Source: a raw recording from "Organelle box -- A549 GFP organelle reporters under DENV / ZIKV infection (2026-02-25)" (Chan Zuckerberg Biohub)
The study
Live A549 human lung adenocarcinoma cells, each well carrying one GFP-tagged organelle marker, were imaged in 3D every 6 h on a spinning-disk confocal in four conditions: two uninfected wells, one with Dengue virus and one with Zika virus.

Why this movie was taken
It is one field of many in a systematic collection for following organelles during infection; it was not chosen for what it shows. It comes from the Zika well, D1 (9 fields filmed with this marker); the same marker was filmed in Dengue well C1 and uninfected wells A1 and B1. Left panel: GFP-tagged EDC4, a P-body marker, as a maximum projection that may not span the whole cell depth (gamma 0.7, fixed contrast, brightest parts can saturate). Right panel: label-free phase, one plane, same field. 0.352 µm per pixel. Four frames, at 0, 6, 12 and 18 h after the first; filming began a few hours after virus was added, dose not given. No channel reports which cells are infected. Cells can move, divide or detach unseen between frames. No correction for bleaching, drift or focus.

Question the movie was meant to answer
Do the distribution and brightness of EDC4-GFP, and the shape and number of the cells, change over 18 h in a Zika-infected well, and if so, in which cells?

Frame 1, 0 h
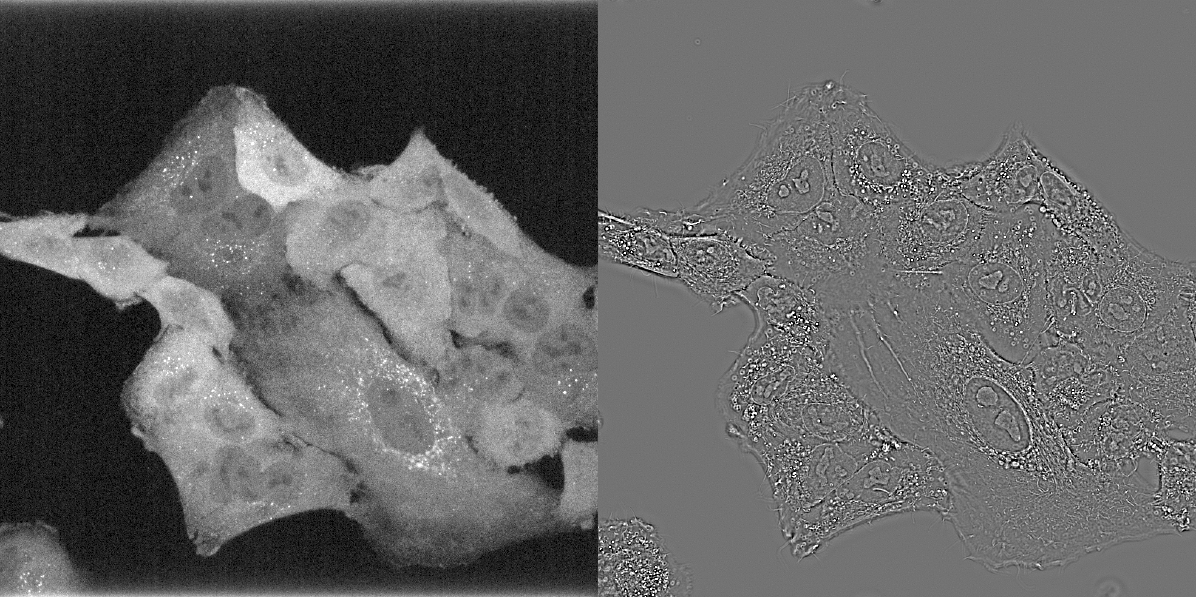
These A549 lung epithelial cells carry GFP on EDC4, the scaffold that brings the decapping enzyme DCP2 together with its activator DCP1. Decapped mRNA is then degraded by XRN1. Most EDC4 normally sits dissolved in the cytoplasm, and some condenses with untranslated mRNA into P-bodies. Zika's RNA genome is also translated and copied in the cytoplasm, at ER membranes. In other work, flaviviruses have dispersed P-bodies or recruited their components, and viral RNA fragments stall XRN1. The experiment asks whether infection shifts this balance and eventually harms the cells.

At this point the cells form a flat, attached island with intact nuclei and clear nucleoli, and none is obviously rounding up or dying. EDC4-GFP is mostly diffuse in the cytoplasm, weaker in nuclei and weakest in nucleoli. Neighbours differ strongly in level, probably because they express different amounts of the tag. Fine puncta cluster beside some nuclei, most densely around the nucleus of one very large, spread cell, while many neighbours show few. These are candidate P-bodies, but such dense perinuclear clusters could also include autofluorescent lysosomes, since phase shows many granules there. The differences between cells already exist hours after virus addition, so they cannot identify infected cells; this frame is an early baseline, not a pre-infection one.

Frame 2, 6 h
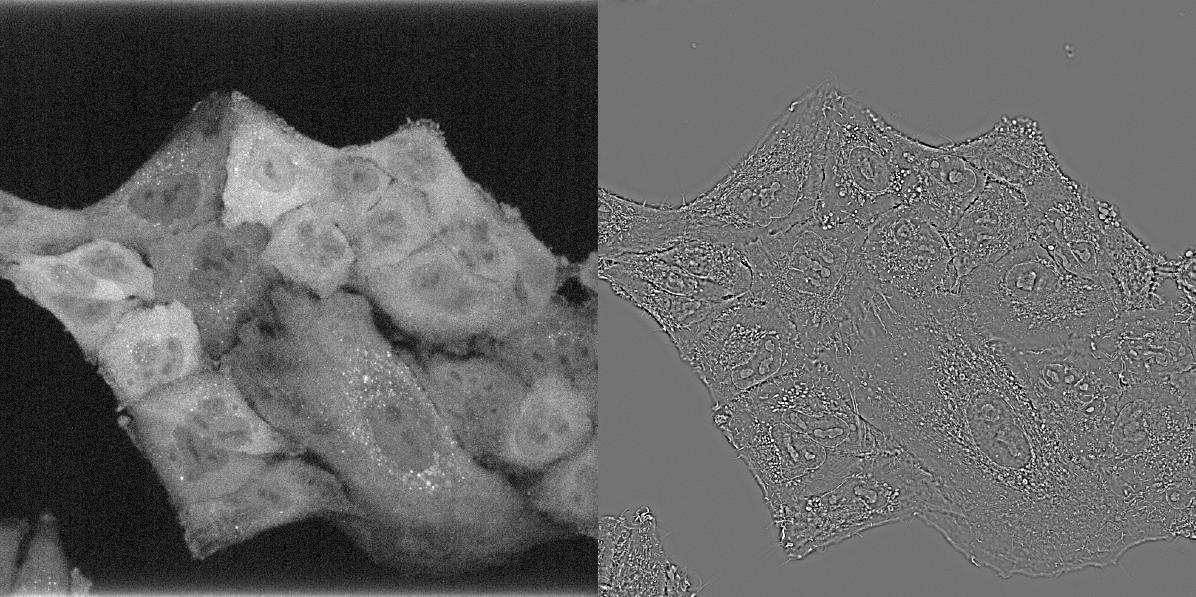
The epithelial island is still attached and motile at 6 h. Cells have repacked along its free edge, where the thin strand of cells has thickened and filled the notch, probably by crawling and spreading. More nuclei are visible there, but with 6 h between frames, division and arrival from outside the field cannot be told apart. No cell is clearly rounding up or detaching, so no virus-induced killing is evident yet.

EDC4-GFP remains mainly diffuse, about 10% dimmer, which is within the range of uninfected fields. The giant cell keeps its perinuclear puncta, but their summed signal has fallen by over a third. P-bodies may be dissolving as more mRNA is translated, or focus and bleaching may contribute. Uninfected fields also lose puncta over this interval, so the drop is no sign that the virus diverts P-body components. The two dim neighbours keep puncta too.

In one free-edge cell the nucleus bends around a granule-packed disc, roughly 8 µm across, that holds less EDC4-GFP and is dotted with puncta. Zika gathers ER into a dense region beside the nucleus where its RNA is copied (PMC7708840), so this could be early remodelling. A Golgi-centrosome zone could look similar.

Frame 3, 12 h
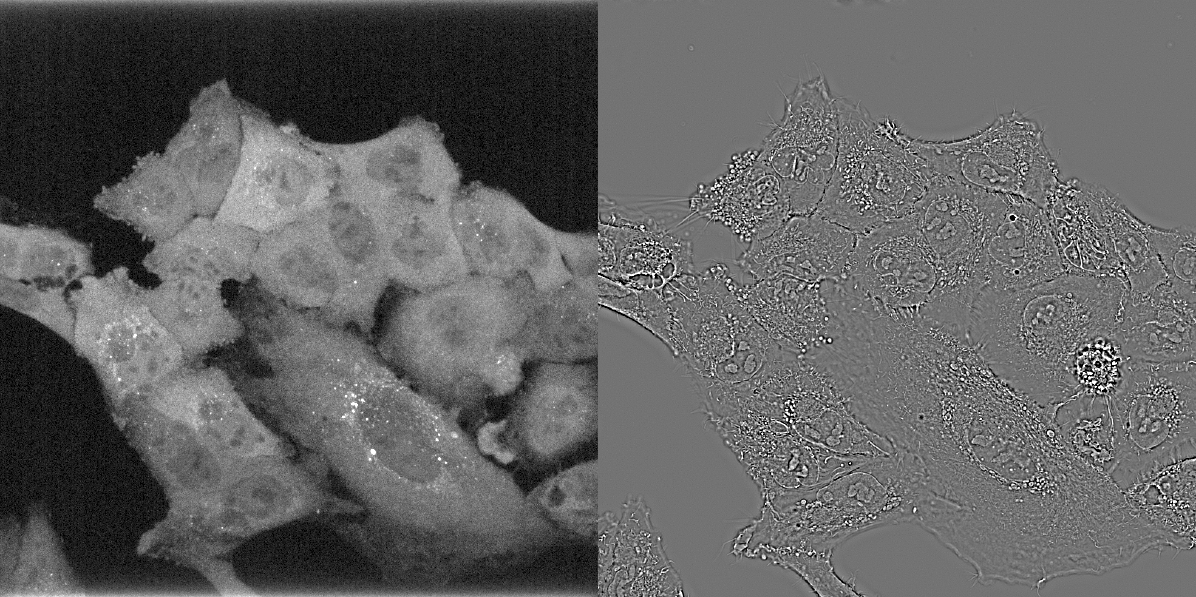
The island is losing cohesion along the strand side, and one cell now looks as if it is dying. Beside the giant cell, a rounded body packed with refractile blebs sits next to a new gap, joined by threads to a shrunken EDC4-bright fragment. This suggests apoptosis, since a mitotic cell would usually round up more smoothly. One death cannot be pinned on Zika. Cell-covered area has also stopped growing, while three uninfected fields gained 14 to 22%.

The broad cell linking strand to island has withdrawn, leaving retraction fibres. Two pairs of smaller cells lie where the dim cells were. The upper pair has similar labelling and may be daughters; the lower pair is brighter, so strand cells may have moved in. The pairs have few puncta, and P-bodies do dissolve in mitosis (PMC3534667).

A strand cell and one beyond the giant cell now contain EDC4-free vacuoles, compatible with Zika's ER-derived vacuolation (PMC6971992) but not specific to it. EDC4-GFP stays mostly diffuse. The giant cell has about as many puncta as at 6 h, some brighter and larger. In a free-edge cell, more and brighter puncta ring the EDC4-poor disc beside the nucleus, not the nucleus itself, and its neighbour shows a similar disc.

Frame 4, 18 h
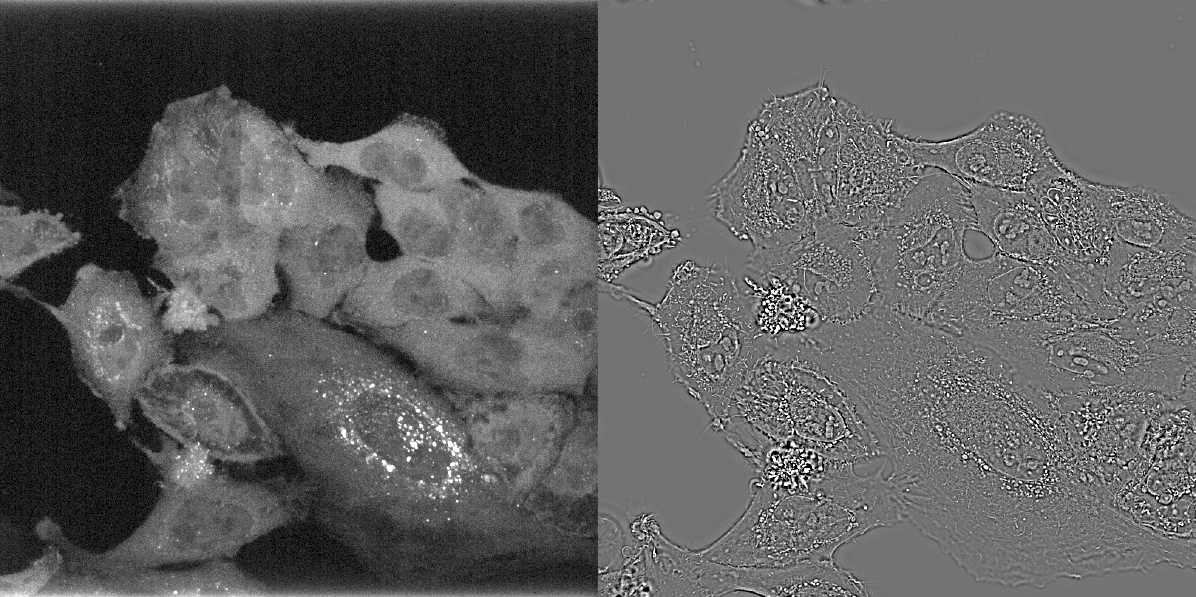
The strand side of the island is breaking up. Two contracted, heavily blebbed bodies that retain EDC4-GFP lie among separated, tapering cells, consistent with apoptosis. The dying cell seen at 12 h is gone, probably detached, and its neighbours have closed that gap. Deaths remain local and cannot yet be assigned to Zika, but total cell cover still has not grown, unlike in uninfected fields.

The giant cell's perinuclear puncta now carry at least three times their 12 h signal, and the brightest rise from about 18 to 70, partly overlying the nucleus. The granules seen in phase there hardly change in number or size, which favours EDC4 condensing, perhaps on untranslated mRNA, over simple lysosome build-up. Its diffuse EDC4-GFP falls, by more than the field does, though bleaching contributes.

The free-edge cell with the EDC4-poor disc has gained brighter linear structures beside it, following granule chains and the nuclear border; finer threads appear in cells at the island's apex. Round P-bodies would not explain these, so membranes or protein aggregates are possible. In the oval neighbour, EDC4-GFP drops to about half in a peripheral band several micrometres wide, and cells beyond the giant cell look mottled. Swollen ER is a plausible cause, since similar clear zones occur in other Zika fields but not in three uninfected ones.

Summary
EDC4 scaffolds the mRNA-decapping machinery. Most of it stays dissolved in the cytoplasm, while some condenses with untranslated mRNA into P-bodies. Zika RNA shares this cytoplasm, so infection could shift that balance.

At 0 h the A549 cells formed an attached island with mostly diffuse EDC4-GFP and perinuclear puncta in some cells, most densely in one giant cell. By 6 h the cells had repacked and filled the free edge, the giant cell's puncta were sparser, and one free-edge nucleus curved around an EDC4-poor disc. At 12 h a blebbed, probably apoptotic cell appeared beside the giant cell, strand-side contacts opened, vacuoles appeared in two cells, and puncta ringed the disc. By 18 h the first gap had closed, two blebbed bodies lay among separating strand-side cells, and the giant cell's puncta carried at least three times their 12 h signal. That cell stayed spread, so strong accumulation of puncta did not coincide with its death. Most other cells kept diffuse EDC4-GFP.

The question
Partly answered. EDC4-GFP redistributes in some cells: strongly in the giant cell (18 h, beginning at 12 h), and in free-edge cells, where puncta and lines gather around an EDC4-poor juxtanuclear disc (6 to 18 h) and a peripheral band loses EDC4 (18 h). Diffuse EDC4-GFP does dim, by about 27% over 18 h, but three uninfected fields dim by 13 to 26%, so bleaching or general change could explain it. No P-body loss is seen beyond that in uninfected fields. Cells repack, separate and bleb, and a few die. Cell-covered area ends within about 10% of its start (7 to 26% growth in two other Zika fields), whereas the uninfected fields gain 53 to 75%. Net growth is therefore weaker in the Zika fields, by division, spreading, loss or migration; with one Zika well this is suggestive, not proof. Which cells are infected cannot be told without infection staining.

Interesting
1. The giant cell's puncta coarsen while it remains attached and its phase granules hardly change. P-bodies may be growing or fusing as translation falls; autofluorescent lysosomes in a polyploid or senescent-like cell are less likely, since untagged cells in another field show weaker spots, but not excluded. Similarly bright puncta exist in an uninfected cell and in another Zika-well giant cell from 0 h, so they do not mark infection. Co-stain DCP1A, LAMP1 and viral dsRNA.

2. Free-edge nuclei bend around an EDC4-poor disc ringed by puncta, followed by vacuoles, lines and an EDC4-poor band. Zika gathers ER beside the nucleus (PMC7708840) and causes ER-derived vacuolation (PMC6971992), and conspicuous clear zones also appear in other Zika fields at 12 and 18 h but not in three uninfected ones. I have moderate confidence that the vacuolation is viral, low confidence for the disc (a dim cell already had a small one at 0 h) and lines. Test with ER and NS4B labels and electron microscopy.

3. Neighbours closed the gap around the first dying cell within 6 h, yet the strand side kept breaking up where two more cells died. Locally spreading infection might weaken adhesion, or crowding and free edges might differ. The contrast is visible, its cause a guess. Map viral antigen, cleaved caspase-3 and E-cadherin.

